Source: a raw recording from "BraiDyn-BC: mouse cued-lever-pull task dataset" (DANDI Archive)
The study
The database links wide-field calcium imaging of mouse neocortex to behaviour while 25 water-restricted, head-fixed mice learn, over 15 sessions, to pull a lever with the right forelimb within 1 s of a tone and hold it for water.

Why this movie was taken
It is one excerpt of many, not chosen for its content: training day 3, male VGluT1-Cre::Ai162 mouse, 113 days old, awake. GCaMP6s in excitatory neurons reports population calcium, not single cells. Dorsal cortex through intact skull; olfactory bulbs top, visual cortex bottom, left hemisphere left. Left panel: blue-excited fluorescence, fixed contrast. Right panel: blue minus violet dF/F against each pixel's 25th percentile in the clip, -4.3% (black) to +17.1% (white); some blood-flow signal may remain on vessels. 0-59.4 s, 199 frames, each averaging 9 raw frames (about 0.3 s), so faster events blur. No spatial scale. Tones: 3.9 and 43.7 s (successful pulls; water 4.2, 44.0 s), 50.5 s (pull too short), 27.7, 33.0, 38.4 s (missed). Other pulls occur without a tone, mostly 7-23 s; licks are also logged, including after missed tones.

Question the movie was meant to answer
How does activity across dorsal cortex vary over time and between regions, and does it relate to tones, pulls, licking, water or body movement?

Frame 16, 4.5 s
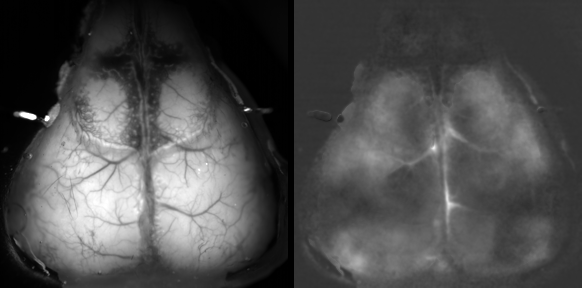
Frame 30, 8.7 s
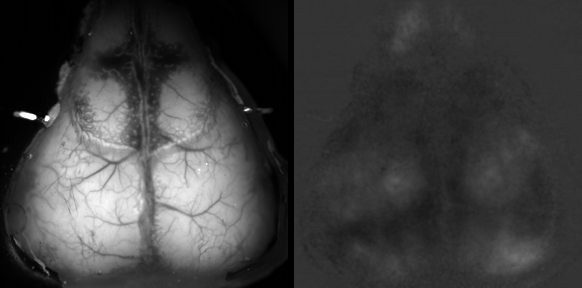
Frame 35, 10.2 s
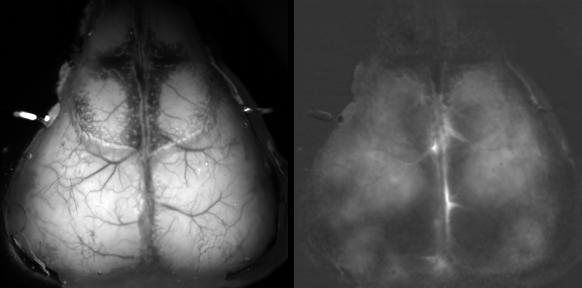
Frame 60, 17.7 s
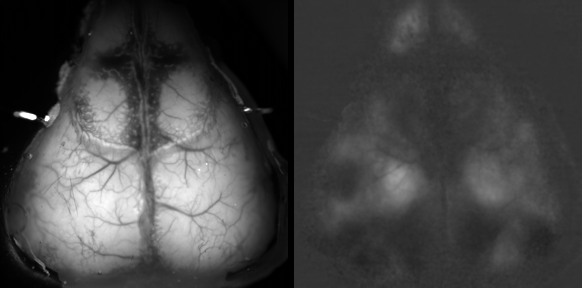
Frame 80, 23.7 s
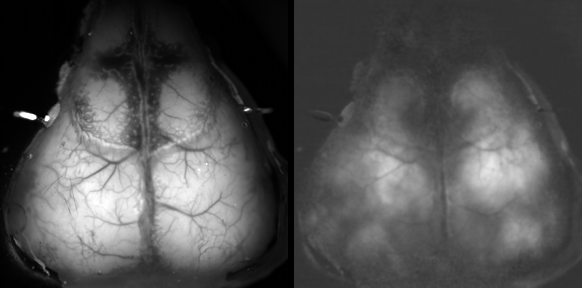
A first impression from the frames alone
Posterior cortex rises shortly before all six tones, possibly through anticipation or because tones are gated to quiet moments. Seen in frames and notes: visual or posterior-medial cortex is raised at 2.1-3.3 s (tone 3.9), 27.3 s (27.7), 31.5-32.1 s (33.0), 36.6-37.2 s (38.4), 42.9 s (43.7) and about 50.1-50.4 s (50.5). The 42.9 s burst is very strong and bilateral, although it is already collapsing by 43.5 s. From the background times, the four tones from 27.7 to 43.7 s are spaced by 5.3-5.4 s, so timing could be learnable. Against anticipation, similar states occur at 20.1-21.9, 55.2 and 57.6 s without a tone. Inference: either the mouse expects the tone, or the task issues tones only after lever inactivity, so tones sample a quiet state. The notes treat each pre-tone rise separately and do not test the coincidence.

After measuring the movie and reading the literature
No consistent visual-cortex rise before the tones
Visual cortex flares up often in this mouse and was rising into only 1 of 6 tones here (8 of 25 across five mice); what is more regular before tones is low activity in movement-related cortex, plausibly because tones are only given after a spell without lever pulls.

The first reader proposed that visual cortex brightens before all six tones, through expectation or because tones sample quiet moments. The test that would settle this, quiet moments with and without a tone, cannot be run here: after removing post-tone and lick periods only two independent tone-free quiet stretches remain in this movie. What follows rests on timing against chance.

The flares themselves are real population signals. At 42.9 s both visual cortices jump to +8.8%, and uncorrected blue fluorescence jumps with them within one 0.3 s frame, too abrupt for blood flow. Similar states occur at 31.5 and 36.6 s.

They are not consistently tied to tones. Visual activity was rising into 1 of 6 tones and above the clip median in the last 0.6 s before 3 of 6. Averaged before the tones it is 2.59%, against 2.54% for shifted tones (p=0.49), without a ramp (p=0.60). Five of six tones have a visual peak in the preceding 2.1 s, but so do 63% of all moments (p=0.28). The same procedure finds the rise after the tone and would usually find an added pre-tone rise of 4-5%, not one of 1-2%. None of four task movies from other mice shows a rise; over 25 tones visual activity was above its clip mean at 8.

More regular is low activity in somatosensory cortex, below its clip mean at 6 of 6 tones here and 20 of 25 overall, although one movie (other3) shows none of it. This makes posterior cortex look bright by contrast: visual activity minus the cortex mean is above chance before tones here (p=0.02), weaker when pooled (p=0.06). The Methods offer a reason: a random 3-4 s interval, extended whenever the mouse pulls; 25 of 25 tones follow at least 3.2 s without a recorded pull. That gating causes the trough is inference. Against it, the trough here is deeper before tones than at other quiet times (z=-0.87 vs -0.37), though these are few and overlap.

So the reader's second alternative is right about lever-gated tones, but there is no consistent visual rise left for it to explain. Anticipation is unlikely: intervals are random by design and the later-trained mice show nothing. What drives the flares is untested. They do not follow gross body load (r=0.00); the paper links visual cortex to pupil dilation in one session, and pupil data are not in the clip. Limits: six tones here, hand-placed regions, one-minute excerpts starting just before a tone, 0.3 s averaging. The nearest papers opened, the source and a self-initiated lever-pull study, leave nothing new in this finding.

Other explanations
1) Temporal anticipation (about 4%). For: three consecutive gaps of 5.3-5.4 s; V minus cortex mean p=0.02. Against: interval random by design; gaps 4.3-24 s across movies; rising into 1 of 6 tones; 0 of 4 other movies, including training days 9-12. Small rises (1-2%) are below detection, and training trend was not tested.
2) Loose windows and display: the reader's windows differ between tones (27.3 to 0.3-2 s before) and grey is set per clip; peaks precede 63% of all moments. This is part of why the coincidence looked general (likely, jointly with the best explanation).
3) Residual blood flow or subtraction artefact for the flares (about 3%). Against: 42.9 s burst rises within one 0.3 s frame and is in uncorrected blue. The violet channel itself is not available.
4) Light, blink or eye movement driving flares: not testable, no eye video; it would not explain a tie to tones.
5) Gross movement driving flares: V against 2 s load bins r=0.00, somatosensory r=0.65; whisker or pupil events are not excluded.

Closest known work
Nearest: PMC12307678, opened. Same data; gives the gating rule and a VISp-pupil link; no pre-tone rise. Nothing is left as new beyond a null result on a few clips.
PMC9671502, opened (passages): self-initiated lever pulls with 3 s lockout, widefield calcium; movement decreases before pulls, pre-pull signals best in limb and latest in visual cortex. Differs: no tone; action, not cue.
PMC13496207, opened (passages): pre-stimulus ramps in visual/parietal cortex attributed to relaxation after the last stimulus, not prediction. Differs: passive audiovisual stimuli, two-photon.
PMC6510533, opened (passages): ongoing bilateral cortical fluctuations in a task with a quiescent period. Differs: visual task.
PMC13738511 and PMC13746218, opened, only abstract-length text available: phase of a spontaneous cortex-wide mode at a randomly timed cue predicts the pull. Differs: no tone-locked rise in the abstract.

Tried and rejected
ROI traces (V, RSP, somatosensory, frontal, V minus cortex mean), hemispheres separately before tones, mean/maximum/slope windows, circular shifts, peak coincidence, time since pull, load correlation, raw-blue check, injected-rise power, rest movie.
Rejected from my own first draft: that visual activity is higher in tone-free quiet than before tones (0.75 vs 0.02), because those quiet times include responses to missed tones; the strict set (0.55) is mostly pre-tone itself. Likewise 'V minus mean equals quiet' (0.60 vs 0.57; strict 0.69) is not independent evidence.
V or RSP minus mean (p 0.01-0.03, uncorrected) is kept as a relative effect, not a posterior rise, since absolute V and RSP are at chance. Pooled it is p=0.06.
Excerpting and averaging: clips are one minute and all begin 3.8-3.9 s before a tone, giving truncated history for first tones; 0.3 s averaging blurs the last moments before a tone; per-clip baseline and contrast affect apparent brightness but not timing.
Not possible: full 30 Hz sessions, pupil and eye video, violet channel, training trend.

